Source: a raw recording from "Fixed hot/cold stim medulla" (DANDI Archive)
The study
The authors image live larval zebrafish while the water flowing past them is warmed and cooled, and ask how neurons of the medulla represent hot and cold.

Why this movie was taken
It is one of many optical planes recorded one after another, each during its own run of the same roughly 18 min temperature sequence; it was not chosen for what it shows. Fish 89, 7 days post fertilisation, nac -/-; Elavl3-H2B:GCaMP6s, plane index 10, aimed at the medulla; neighbouring regions may be included. The indicator is in neuronal nuclei: each small spot is a nucleus, brighter when its neuron is active. One grey panel, 0-1068 s, 171 frames, each a 6.3 s average of 15 raw frames, so faster changes are blurred. Pixel 0.893 µm; light smoothing, fixed contrast, no motion or bleaching correction; focus may drift, fine speckle is photon noise, and the picture may be rotated or mirrored. Approximate water temperature (°C): 24.8 at start; 18.3 by 76 s; 25.8 by 103 s; 24.3 by 135 s; 31.1 by 158 s; 28.8 by 192 s; 34.8 by 220 s; about 32.5 at 246-318 s; 18 at 411-496 s; 25.4 at 538-625 s; about 32-33 at 654-739 s; 25.5 by 804 s; 18 at 918-969 s; 30 at 1005-1017 s; 25.3 by 1049 s; 31.3 at end.

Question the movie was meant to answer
Does the fluorescence of nuclei in this plane change with water temperature, and if so which nuclei, where and when?

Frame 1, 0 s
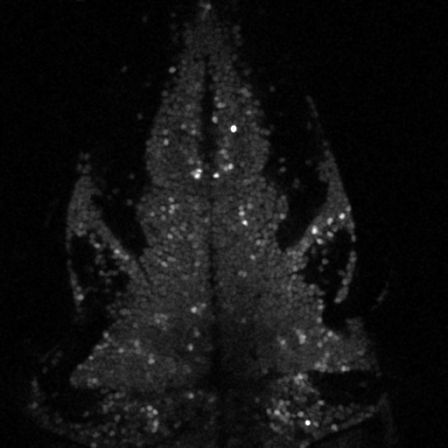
The brain of a live seven-day zebrafish larva is held near 25 °C, about to be cooled and warmed by the water flowing past it. Known from other work, trigeminal and other somatosensory neurons detect temperature and excite hindbrain neurons, which separate signals for hot, cold and temperature change and feed swimming circuits. When a neuron fires, calcium enters the cell and reaches its nucleus, where H2B-tethered GCaMP6s brightens, reporting spiking slowly and indirectly.

The tapering end, split by a midline gap that is probably ventricle, is likely the medulla narrowing toward the spinal cord. The lateral wings would then be cerebellar, and the broad opposite end midbrain; this orientation is inferred. Packed nuclei mark cell-body layers, and the dark pockets among them are probably neuropil, where axons and dendrites carry no nuclear indicator.

Most nuclei are dim, consistent with low calcium. Sparse bright ones include clusters on both sides of the midline in the presumed medulla, one very bright nucleus off the midline, and groups in a lateral wing and at the broad end. They may be firing spontaneously, or simply contain more indicator. One frame cannot separate these, so the test is whether nuclei change repeatedly with cooling or warming.

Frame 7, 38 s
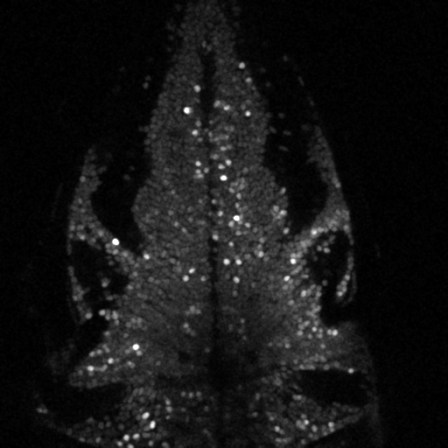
Neurons in the hindbrain may be starting to respond to cooling, but most of the turnover since the start cannot be read as firing. Over the first 25 s or so the brain shifts through the optical plane: the medulla's outline and the lateral wings change shape, and different nuclei come into view. The very bright off-midline nucleus is gone early, so it may have left the plane rather than fallen silent.

From about 25 s the anatomy holds steadier, making change in the same nuclei more credible. Several beside the midline stay bright or brighten, while a cluster along one lateral hindbrain margin gains signal through 38 s. Calcium is probably building up in a sparse subset, since most neighbours stay dim. Cold-driven input is one explanation; spontaneous activity, swim-related firing and residual drift are others. The apparent bias to one side could also reflect tilt, so recurrence at the later coolings will be the better test.

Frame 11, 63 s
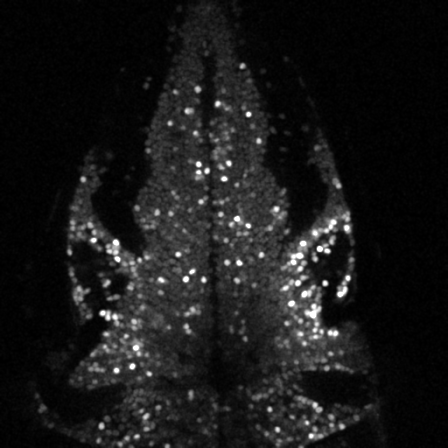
Neurons in the lateral hindbrain and presumed cerebellar wings are being recruited in large numbers as the water cools toward 18 °C. The tissue outline barely moves, and the same nuclei brighten over successive frames, so drift is now an unlikely cause for most of them. The rise builds on one side by 44-50 s. It then strengthens and spreads along that margin, while the opposite wing joins more weakly by 57-63 s. The response is therefore bilateral, though still uneven, perhaps because of tilt.

Medullary recruitment is sparser: scattered nuclei on both sides of the midline turn on among dim neighbours, while some bright earlier fade, including a few at the broad end. Such mixed changes argue against a uniform optical effect.

The gradual climb probably reflects sustained firing, with nuclear calcium accumulating behind it. Cold drive fits, but absolute temperature, cooling rate and swimming remain confounded. If the neurons signal cooling rate, they should decline during the steady cold hold later.

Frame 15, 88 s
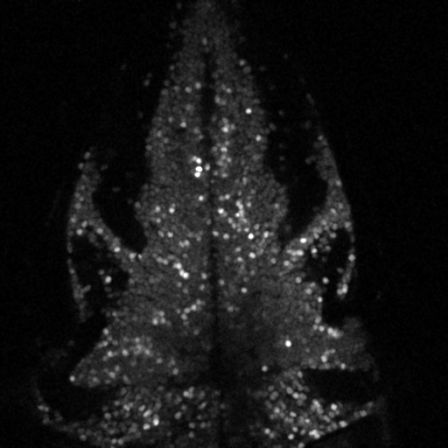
The lateral hindbrain and presumed cerebellar neurons are losing their cold-period activity as rewarming begins. Their nuclei stay bright through 69-75 s, as the water reaches its minimum, while more medullary neurons join on both sides of the midline. By 82 s the lateral nuclei dim at nearly unchanged positions, and by 88 s the wings keep only about a third of their peak signal. Firing has probably dropped, letting nuclear calcium clear over several seconds. Low temperature or active cooling could each have driven them, since both end together here; the long cold hold remains the test.

The medulla follows more slowly, holding about 60% of its peak at 88 s. A tight group beside the midline stays bright, others there fade, and a chain of medullary nuclei remains active off the midline. Midbrain nuclei also climbed with cooling, peaked at 75 s and are fading, so their brightness at 88 s is a remnant of the cold response rather than a new response to warming. The brain slides smoothly by about 2 µm between 63 and 88 s, so isolated nuclei that appear or vanish then, including a new bright lateral one, may have crossed the plane.

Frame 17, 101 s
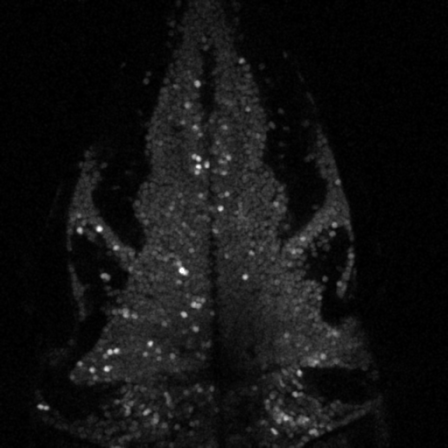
Neurons of the medulla and midbrain are finishing their decline from the cold response while warming continues. Most nuclei still bright at 88 s lose much of their signal by 94 s, including the medullary chain off the midline, and few remain by 101 s. Firing has probably stopped, leaving calcium to clear from the nuclei. The fall is continuous from the peak at 69-75 s and simply trails that of the lateral neurons, which suggests slower release from cold drive. The brain also slides steadily, by about 3.5 µm from 63 to 101 s, with no smearing; so gradual a movement fits tissue or mount responding to temperature better than a swim.

A small subset behaves differently. The tight midline group and a neighbouring off-midline pair stay bright, while a few nuclei in one lateral wing and the presumed cerebellum brighten by 101 s. These could be warming-activated neurons, though they are mostly on one side. The displacement probably also changes depth, so single-nucleus changes remain uncertain.

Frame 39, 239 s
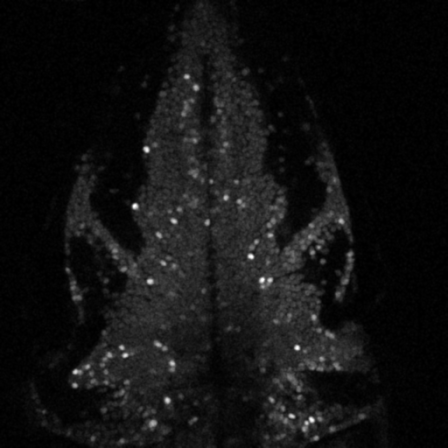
Hindbrain neurons fire in a brief, nearly synchronous burst as the second warming step reaches its 35 °C peak. At 220 s nuclei of the lateral medulla on both sides, the wing junctions and a column beside the midline light up within one 6 s step; by 226 s most have dimmed, with a few lateral cells lasting to 239 s. Such synchrony fits a swim command with its feedback, though no tail recording is shown. Heat probably triggered it, because two other planes of this fish, recorded in separate runs, jump at the same point of the sequence.

Before it, activity is sparse. A small cluster beside the midline, toward the midbrain, is brighter at 101, 144-151 and 207 s, during warming, and weaker between. Warming may boost it, but it was already visible at 19 s in steady water. It vanishes from 226 s as the visible anatomy changes with depth, so its absence at 239 s says little about heat. Neurons along one lateral margin and near the midline brighten around 126-138 s and 188-195 s, in or just after cooling; the plane is also shifted then, so cooling drive is uncertain.

By 239 s a ring of nuclei around a dim zone in the presumed cerebellum or midbrain has joined, as has a tight pair in the hindbrain near the presumed cerebellum.

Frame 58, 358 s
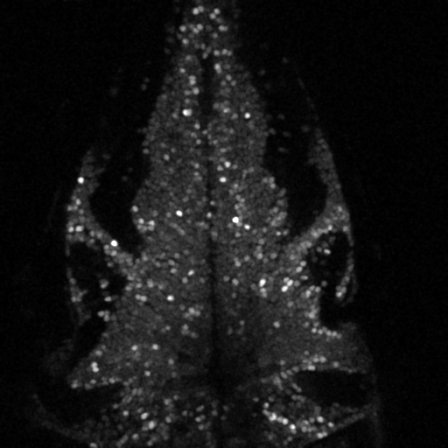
Neurons across the hindbrain are being recruited as the water leaves its hot plateau and cools. Most nuclei are quiet at 258-295 s, so sustained heat drives only a sparse set in this plane. One tight pair near the presumed cerebellum is in that set: it comes on around 239-244 s, stays bright through the whole hot hold and weakens slightly by 358 s. Sustained heat drive is plausible, though one episode cannot exclude spontaneous firing. The ring of nuclei seen at 239 s is gone by 258 s, so it was brief or left the plane.

At 302 s the lateral margins of the medulla brighten on both sides while nuclei look smeared, and the excess is largely gone by 308 s; a swim probably caused both, as at 220 s.

From 339 to 358 s, nuclei multiply at the medulla's tapering end, along the midline, in the lateral wings and beside the cerebellum. Interpolation puts the water near 26 °C at 358 s, still above its starting value, so falling temperature explains this better than absolute cold. At the tapering end the dim tissue brightens as well, so part of that gain may come from the tip moving into the plane. The coming 18 °C hold should show whether firing adapts.

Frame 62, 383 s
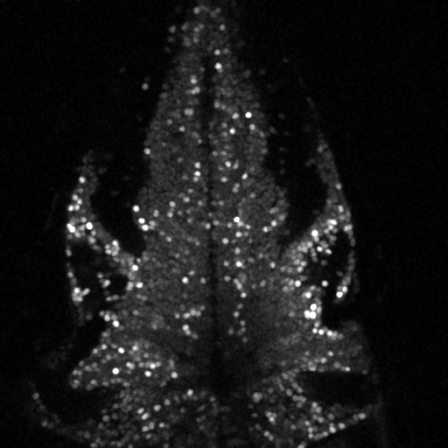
Cooling is now driving a second, broader wave of hindbrain recruitment, while some of the earlier responders drop out. With tissue outlines nearly steady, nuclei in both lateral wings and the adjoining hindbrain margins brighten progressively from 364-371 s to 383 s. A similar population rose during the first cooling, so this bilateral recurrence strengthens the case for thermal drive over chance activity. Neurons near the broad end, in the presumed cerebellum, also join, most densely on one side, and a row parallel to the midline gains signal more gradually.

By contrast, many nuclei at the medulla's tapering end and a bright midbrain chain fade, although interpolation has the water still falling, from about 26 to 22 °C. I therefore credited falling temperature too broadly: early responders may be signalling cooling onset or adapting, whereas the late-building group may depend on colder water or integrate cooling input. Slow nuclear calcium accumulation probably contributes to its ramp. Small changes around the wing cavities leave some single-cell matches uncertain.

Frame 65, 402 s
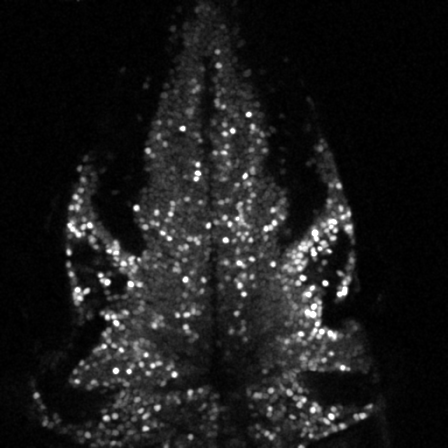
Cold-recruited hindbrain neurons are still gaining activity as the water approaches 18 °C (about 19 °C at 402 s, by interpolation). With outlines steady, the same nuclei brighten step by step from 383 to 402 s in both wings. The adjoining lateral hindbrain fills in most densely on one side, where formerly dim neighbours light up between the bright cells. Such a ramp, without an early peak, fits firing that grows with cold or integrates cooling input; slow nuclear calcium accumulation would add to it.

Medullary neurons near the midline join more selectively: a small cluster and scattered cells on both sides strengthen, as does a nucleus farther toward the tapering end. Meanwhile the tapering end keeps dimming, and one strongly active off-midline neuron and a few at the lateral margin lose signal. Onset-type and late-building responses therefore lie intermingled in places, and uniform cooling-dependent brightening of the indicator cannot explain both. The coming hold will separate cooling rate from cold itself.

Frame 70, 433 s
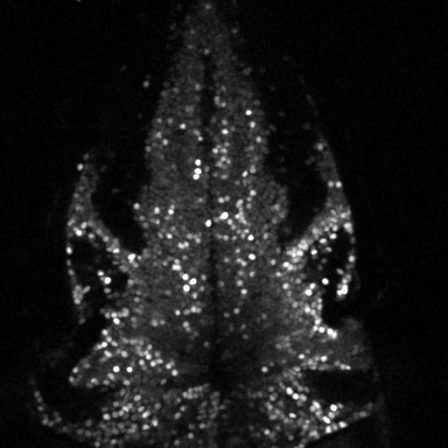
Neurons across the hindbrain and presumed midbrain reach their peak just as the fall to 18 °C ends, at about 415-421 s, and then begin to adapt in constant cold. Nuclei in both wings and the adjoining hindbrain margins dim progressively, to roughly 60-75% of their peak by 433 s. The medullary rows beside the midline, which gained most between 389 and 415 s, after the wings, turn over at the same time. Because temperature is no longer falling, this weakens my suggestion that the ramp simply tracked cold. Firing driven by cooling rate, or a cold response that adapts, fits better; slow nuclear calcium clearance would stretch the decline.

A few neurons near the midline do the opposite. A small off-midline group toward the cerebellum strengthens from 415 to 427 s and stays bright, and one across the midline brightens late. The tight cluster beside the midline also persists. These could signal sustained cold or integrate earlier input, so the medulla is mixed.

The brain also shifts slightly in depth here, which could explain isolated losses, including a pair at the tapering end, but hardly a decline shared by every region.

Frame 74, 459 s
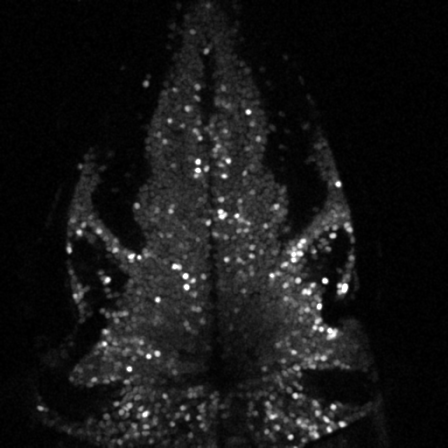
Hindbrain neurons keep adapting while the water stays near 18 °C, leaving a sparser active set. With outlines steady, nuclei beside the midline, in both wings and in the presumed cerebellum fade frame by frame from 433 to 459 s. After the first cooling, lateral nuclei lost most of their signal within about 10 s of rewarming, so calcium clearance alone probably cannot explain this slower decline. Firing seems to subside gradually, favouring an adapting cold response over a pure cooling-rate signal. Lateral hindbrain cells on one side hold their signal better than their counterparts.

The persistent candidates are also separating. In the off-midline group toward the cerebellum, two nuclei and an adjoining pair stay bright while a neighbour fades by 452-459 s; the tight midline cluster likewise loses one member. A small medullary cluster across the midline stays bright through 459 s. These survivors may encode sustained cold, or fire tonically regardless of temperature. An isolated neuron brightening only at 459 s is more likely spontaneous.

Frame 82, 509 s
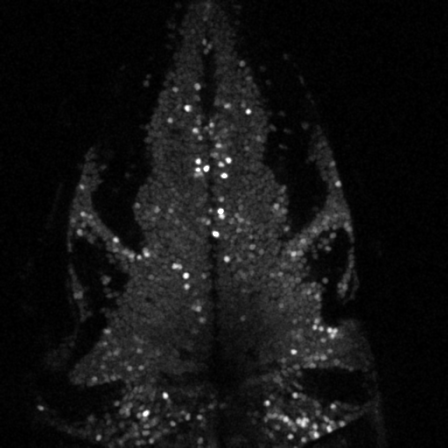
Lateral hindbrain neurons are losing the activity that had survived the cold hold, now that rewarming has begun (about 20 °C at 509 s, by interpolation). Through 490 s, while the water stays near 18 °C, many nuclei along the wings and lateral margins fade only slowly. By 503 s they are dimmer, and by 509 s most have dropped sharply at unchanged positions. This two-speed decline supports cold responses that adapt but keep a sustained component; pure cooling-rate coding would not predict such residual activity. Warming could remove cold drive or recruit inhibition.

Medullary neurons near the midline are less affected. The tight midline cluster stays bright, and several cells on both sides strengthen. A midline neuron switches on by 484 s, during constant cold, and remains bright, so it may be integrating input slowly or firing spontaneously. In the off-midline group toward the cerebellum, one nucleus persists while the adjoining pair dims. Further warming should separate cold-dependent firing from tonic activity.

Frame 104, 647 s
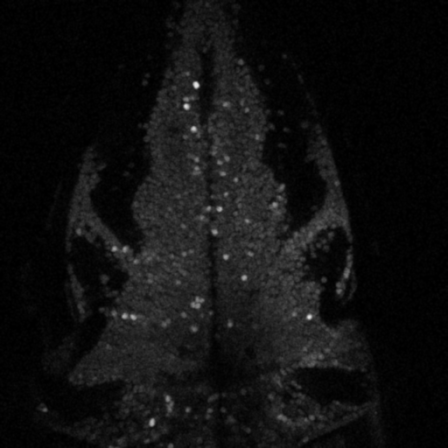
Hindbrain neurons are switching from cold-related activity, through a mixed state at about 25 °C, to a sparse set as the water warms again (about 31 °C at 647 s, by interpolation). By 534 s the wings and lateral margins have dimmed, and the off-midline group toward the cerebellum that outlasted the cold hold is silent. Its fall starts during rewarming, before the largest displacement, which supports cold-dependent rather than tonic firing. The tight midline cluster weakens too. The midline nucleus that switched on at 484 s stays bright to about 546 s, outlasting the cold, and an off-midline medullary nucleus stays bright well into the 25 °C period.

From about 530 to 615 s the visible anatomy differs markedly from that of the cold hold, so the brain has changed depth. Neurons that appear along one lateral margin by 553 s, and in the middle hindbrain by 622 s, could be different cells entering the plane, or could be firing spontaneously; steady temperature offers no thermal step to explain them.

By 647 s most of these have faded. Beside the midline toward the midbrain, the small cluster seen in earlier warmings is brighter again, alongside a few lateral cells on both sides. It is faintly visible by about 609 s, before warming begins, so warming may boost it but is not required.

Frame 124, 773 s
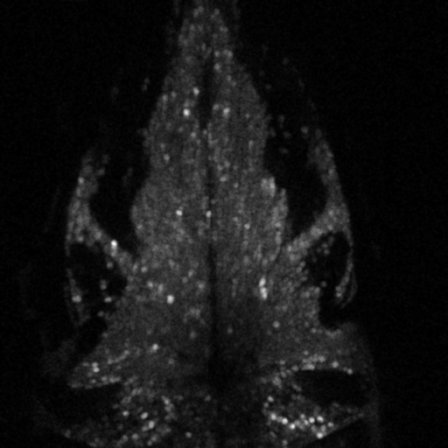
Heat keeps a small set of neurons active while most of the hindbrain is quiet. A tight pair near the presumed cerebellum appears around 690 s, strengthens through 741 s and is still bright at 773 s. Its place and arrangement match the pair of the first hot hold, and it was absent between, so sustained heat drive is now likely; the delay of about half a minute after the water reached 33 °C suggests slow integration. Groups at the broad end, presumably midbrain, recover from a low during fast warming and build on both sides from 666 to 773 s, while nuclei in one lateral wing, brightest near 660 s, stay visible until about 729 s.

The cluster beside the midline toward the midbrain, bright at 647 s, has mostly faded by 666 s, when a similar group appears across the midline and fades by 691 s. The brain shifts in depth over these frames, so this exchange may show different cells rather than a brief warming response. The persistent medullary nuclei near the tapering end favour tonic firing.

At 773 s (about 29 °C, by interpolation), nuclei smear lengthwise, probably from swimming, so the diffuse brightening there cannot yet be read as cooling-driven recruitment.

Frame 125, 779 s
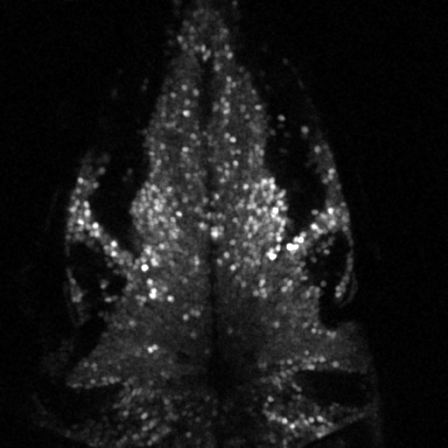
Neurons across the hindbrain have fired almost together, probably around the swim suggested by the smearing at 773 s. Within one 6 s step, nuclei brighten densely in the lateral medulla on both sides, along both wings and their junctions with the hindbrain, in a midline cluster, and more sparsely toward the tapering end. Sharpness has largely returned, and with nearly unchanged outlines it cannot explain gains of about fourfold in the middle medulla.

The water is still about 28 °C by interpolation, so absolute cold is not the drive. The abrupt, symmetrical onset differs from the gradual ramps of earlier coolings and recalls the bursts at 220 s, at peak heat, and at 302 s, in steady heat. A motor command with sensory feedback fits all three. Two other planes of this fish show no burst at this point of the sequence, so the fish probably started this one itself, although cooling may have added input. Rapid fading would favour a swim.

Recruitment is selective: presumed midbrain nuclei gain little. The pair near the cerebellum looks somewhat weaker, but the frame is still partly blurred, so waning warm drive cannot be inferred.

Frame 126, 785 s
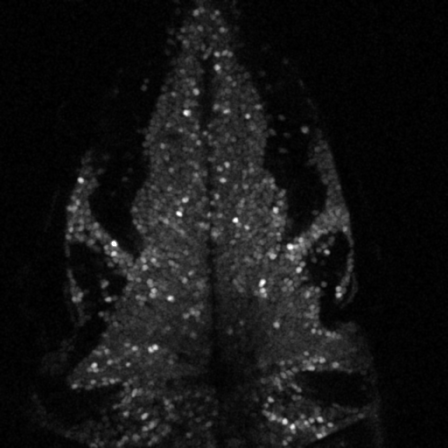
The synchronous hindbrain burst has ended even though the water is still cooling (about 27.5 °C by interpolation). Within one 6 s step, neurons of the lateral medulla lose nearly all their extra signal on both sides, as does the midline cluster. The wing junctions dim too, keeping only a few bright nuclei. Firing probably stopped almost as abruptly as it began, leaving calcium to clear. This favours a swim command with its sensory feedback over cooling-rate drive, which should persist. Cooling may still have triggered the swim.

So complete a loss is quick for a nuclear indicator. Dim medullary nuclei now look crisper, so a small return in depth may have exaggerated it.

Some neurons do not share the burst. A medullary nucleus near the tapering end stays bright, again suggesting tonic firing, and midbrain groups change little. One cell off the midline, a lateral hindbrain pair and a few presumed cerebellar nuclei brighten; they are candidate cooling responders or post-swim cells.

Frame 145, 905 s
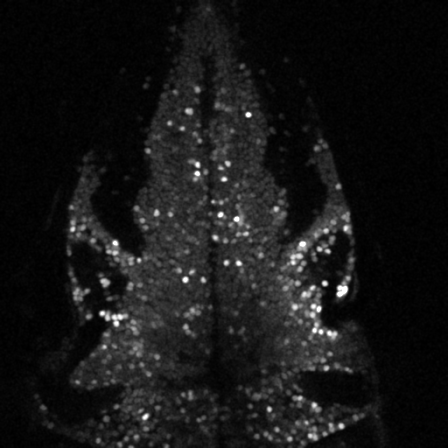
Lateral hindbrain and wing neurons are entering a third cold-associated response, after an earlier, separate wave ended when cooling paused. Following the burst, wing activity climbs again until 804-810 s as the water falls to 25.5 °C. It then fades to baseline by about 848 s while temperature holds near 24-25 °C. When cooling resumes after 867 s the same regions relight, visibly by about 886 s, and by 905 s they brighten strongly on both sides with steady outlines. Activity that stops with the pause and returns with renewed cooling points to falling temperature as an important drive, with colder water strengthening it.

Nuclei at the tapering end, bright to 804 s, dim by 823 s, but the tissue there dims too, so part of that loss is probably movement. The heat-associated pair near the cerebellum also goes out, between 804 and 816 s, near the temperature at which it weakened in the earlier cooling.

Paired medullary groups flanking the midline strengthen, and new cells join nearby. One off-midline nucleus stays bright throughout, favouring tonic firing. The lateral pair I proposed as cooling responders at 785 s fades by 823 s, so post-swim activity is likelier.

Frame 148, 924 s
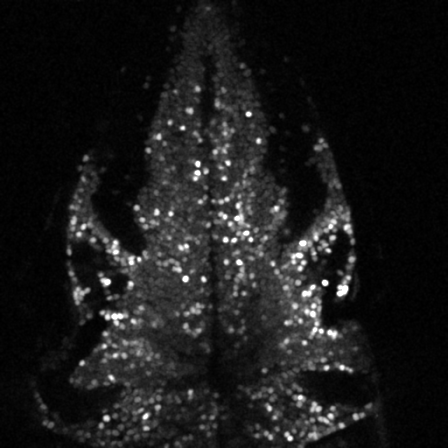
Medullary neurons are now joining the cold response in large numbers, about 10 s behind the lateral hindbrain and wing neurons. Their rise is modest to 911 s; as the water reaches about 18 °C, dim nuclei beside the midline light up at 917 s, most densely on one side, and by 924 s they form loose rows parallel to it, with a sparser group across the midline. Small depth changes around one wing could add a few cells, but not this regional gain.

The same order held in both earlier coolings, when medullary rows gained most at about 69 s and 389-415 s, after the wings were already bright. The lag suggests that medullary neurons need colder water or integrate input, perhaps relayed from lateral cells. A swim command is unlikely, since this activity builds over several frames without smearing.

The flanking midline groups persist, and presumed cerebellar nuclei strengthen, mainly opposite the denser medullary side. Both wings are still gaining overall, though some lateral hindbrain cells level off by 924 s.

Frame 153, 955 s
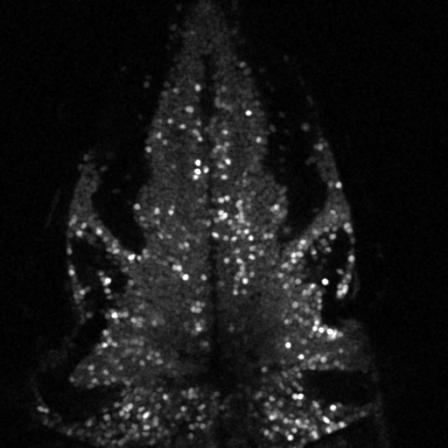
Hindbrain neurons are adapting during the third cold hold, with the lateral population declining first while much of the medullary group persists. The water stays near 18 °C, yet nuclei in both wings and the adjoining lateral hindbrain dim progressively from about 930 s, to roughly 60-65% of their peak by 955 s, leaving some bright cells and a short row along the margin. This repeats the second hold, supporting cold responses that adapt rather than simple tracking of temperature.

The medullary rows beside the midline hold about 85% of their peak on their denser side, with only some members weakening, whereas their sparser counterparts across the midline lose about a third. Such persistence argues against a brief swim burst and fits sustained cold drive or slow integration. The tight midline cluster also remains bright.

Presumed cerebellar groups near the midline nearly vanish on one side and persist more weakly on the other, though a slight depth change may contribute. Two lateral neurons brighten abruptly at 955 s, probably spontaneously.

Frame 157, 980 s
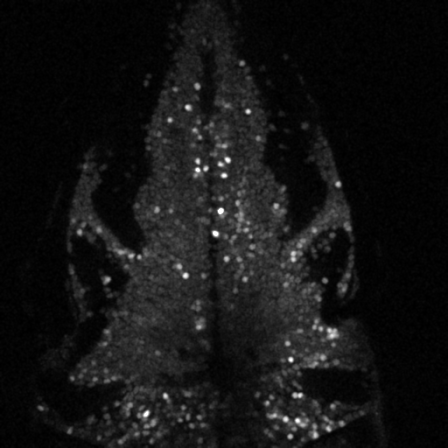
Medullary neurons are now adapting too, and the remaining lateral cold activity falls away as rewarming begins (about 20 °C at 980 s). Many nuclei in the rows beside the midline dim step by step from 955 to 967 s while the water is still near 18 °C, so the persistence I stressed at 955 s was largely delayed adaptation. Lateral hindbrain and wing nuclei also decline slowly at first, then drop sharply by 980 s. This repeats the second hold's two-speed decline, supporting an adapting response with a cold-dependent remainder, though a slight depth change may add to the last step.

Two neurons beside the midline stand out among fading neighbours. One has been bright since about 905 s; the other strengthens from 942 to 967 s, and both stay bright through 980 s. They lie in the same two places as a neuron that came on near 396 s in the second cooling and one that switched on at 484 s during its hold. The late riser therefore comes on 50-75 s into constant cold both times, which favours slow integration of cold input over chance firing. The flanking midline groups persist. One of the lateral neurons I called spontaneous stays bright until 974 s and fades with warming, so cold drive is also possible.

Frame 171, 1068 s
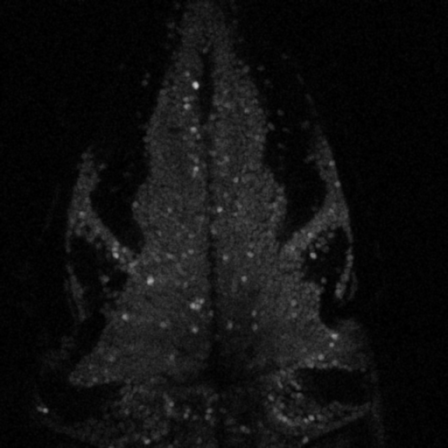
Hindbrain neurons finish by reversing with temperature: the remaining cold activity clears on fast warming, a brief burst accompanies that warming, and a small response follows the last cooling. By 993 s (about 25 °C, by interpolation) the medullary rows have largely faded. At the same moment nuclei smear slightly and cells in one wing, the middle medulla and the presumed cerebellum brighten, fading by 1005 s. Two other planes of this fish burst strongly at this point of the sequence, so a warming-evoked swim is likely. The flanking midline groups are nearly silent by 1011 s, consistent with cold dependence, although the brain has slid by nearly 4 µm. The two midline neurons outlast them, fading after 999 s.

The cluster beside the midline toward the midbrain brightens at 993 s, vanishes in steady heat and lights up again at 1068 s. Warming may boost it, but the same arrangement was at least as bright in the 18 °C hold at 942 s and in steady heat at 263-301 s, and it disappears when the plane shifts. It is therefore not a specific warming-rate signal.

As the water cools from 30 to 25 °C, medullary and some wing neurons brighten by 1037 s; activity beside the midline peaks at 1042-1055 s, then fades with warming. A cold threshold alone cannot explain this, but shifted depth makes it uncertain which cells take part. Midbrain groups also rise, then dim on rewarming, as in earlier warmings.

